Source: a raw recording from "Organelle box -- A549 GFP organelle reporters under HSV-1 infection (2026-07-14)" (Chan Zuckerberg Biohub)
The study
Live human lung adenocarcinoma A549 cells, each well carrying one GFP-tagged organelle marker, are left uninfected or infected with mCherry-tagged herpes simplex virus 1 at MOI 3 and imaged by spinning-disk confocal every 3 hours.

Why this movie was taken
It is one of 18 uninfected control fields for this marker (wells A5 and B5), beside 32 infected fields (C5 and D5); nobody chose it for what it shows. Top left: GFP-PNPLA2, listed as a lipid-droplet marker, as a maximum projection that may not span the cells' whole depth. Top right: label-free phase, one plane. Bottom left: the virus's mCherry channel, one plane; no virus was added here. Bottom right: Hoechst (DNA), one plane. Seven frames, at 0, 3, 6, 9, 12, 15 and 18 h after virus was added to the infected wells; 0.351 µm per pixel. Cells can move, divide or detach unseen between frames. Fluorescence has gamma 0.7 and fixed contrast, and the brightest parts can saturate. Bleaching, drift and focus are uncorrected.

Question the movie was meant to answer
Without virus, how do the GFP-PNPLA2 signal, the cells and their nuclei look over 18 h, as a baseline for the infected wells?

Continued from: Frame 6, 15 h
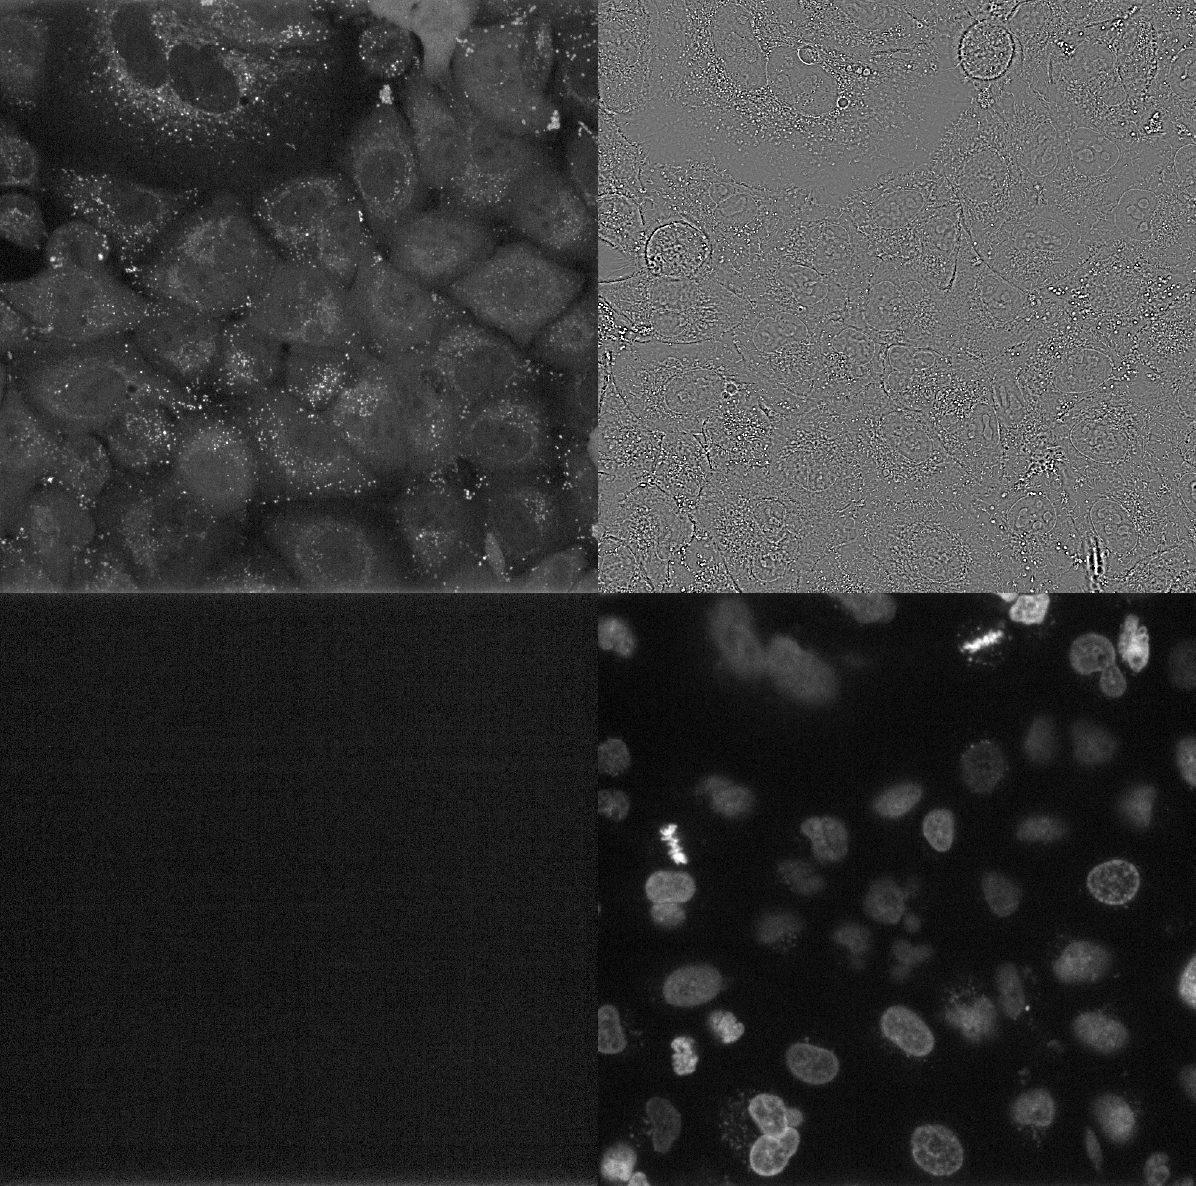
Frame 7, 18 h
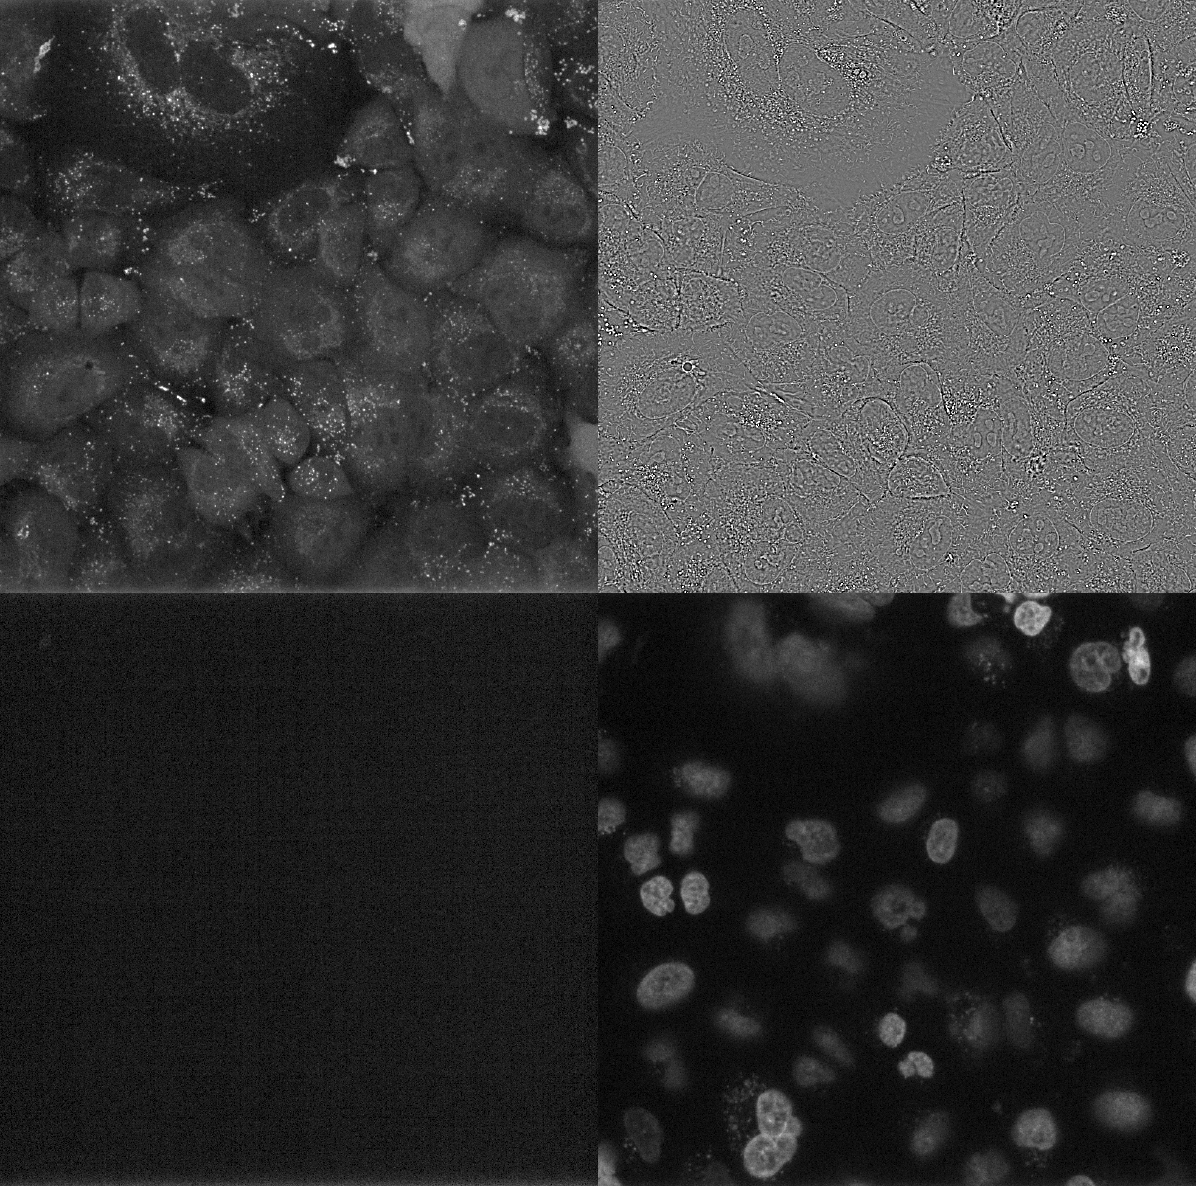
Division dominates this interval, and the sister cells are already respreading: no fully rounded cell or metaphase bar remains. At the left, the metaphase cell and its lobed neighbour are replaced by four small nuclei, most simply two divisions, with the lower pair in cells sharing a straight new border. Lower centre, two neighbouring bright-rimmed nuclei have each become a pair of nuclei about half as large. In the upper middle, a grainy nucleus has become two small ones in cells parted by another straight border, and the nucleus with coarse foci at right now appears as two closely apposed nuclei. Bright rims and foci therefore did not signal damage in these cells and may have preceded mitosis. Daughters of the upper metaphase cannot be assigned confidently.

GFP-PNPLA2 stays diffuse and punctate. The compact lower-centre sisters hold similar numbers of puncta, as expected if many small organelles scatter between daughters.

The bright nucleus at upper right remains lobed without dispersing, which further weakens a death reading. The giant binucleate cell persists. Hoechst specks beside several nuclei could be micronuclei, debris or dye-filled vesicles. mCherry is blank apart from one faint smudge on an intense GFP body, probably autofluorescent debris, so dividing, misshapen and bright-rimmed nuclei all belong to the virus-free baseline.

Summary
In these A549 cells, PNPLA2 starts breaking down stored triacylglycerol at droplet surfaces, so GFP-PNPLA2 shows where the lipase sits, not how active it is. Throughout, the lipase was divided between diffuse cytoplasm and puncta, probably on droplets. Puncta were most prominent at 0 h, fell by about a third per cell area by 6 h, then declined slowly, and were still present at 18 h, often clustered around nuclei. The diffuse pool also dimmed by about a quarter by 6 h.

The cells spread and crawled into open space, making the layer nearly continuous by 6 h. Some cells died: one near the giant cell had condensed DNA bodies at 0 h and was breaking apart by 3 h, and a pyknotic nucleus at the upper edge had probably fragmented by 12 h. Proliferation ran throughout and was most evident late. A rounded cell with a metaphase-like bar was present at 3 h, paired DNA bars at 6 h gave way to interphase-like nuclei at 9 h, two cells were in mitosis at 12 h, and two more had metaphase-like bars at 15 h. By 18 h new small pairs of nuclei lay at the left, lower centre, upper middle and right, consistent with about six divisions since 15 h.

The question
The movie answers partly. Without virus, GFP-PNPLA2 stays both diffuse and punctate, but the puncta weaken early (compare 0 with 3 to 6 h). Three other control fields show the same direction of change, so early dimming in infected wells would not by itself indicate infection. Bleaching and focus prevent a purely biological reading, and without a lipid dye the puncta cannot be equated with fat. The cells form a mostly attached, proliferating layer with mitosis from 3 h and some death (0 to 12 h). Nuclei include smooth, lobed, mitotic and bright-rimmed forms (especially 12 to 18 h), and mCherry is essentially blank. Three-hour gaps and single-plane Hoechst leave division and death rates unmeasured.

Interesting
1. A cell with clustered, lobed nuclei can be followed from 0 h. It travels along the lower edge until 15 h, fastest from 3 to 9 h at roughly 8 µm per hour, keeping a similar nuclear form to 18 h. It may be a viable product of failed division or mitotic slippage. Its persistence is fairly clear, its origin unknown. Faster imaging with labelled histone and membrane, plus a caspase reporter, would test this.

2. The giant cell probably has two nuclei, clearest at 15 and 18 h. A faint second nucleus lies nearby at 0 h and the pair touch by 9 h, so the nuclei may have moved together rather than formed during the movie. Confidence is moderate, because a neighbour could overlap early on. Z-stacks with a membrane marker would test it, and DNA content would show ploidy.

3. Several nuclei with bright rims or coarse foci at 15 h were replaced by pairs at 18 h, so this look may mark cells about to divide. HSV-1 also pushes chromatin to the nuclear rim (PMC5378911), so a rim alone could mislead in infected wells. Confidence is moderate: the lobed cell had bright rims without dividing, and focus affects rims. Frequent imaging with a mitotic marker such as phosphorylated histone H3 at the endpoint would separate these.

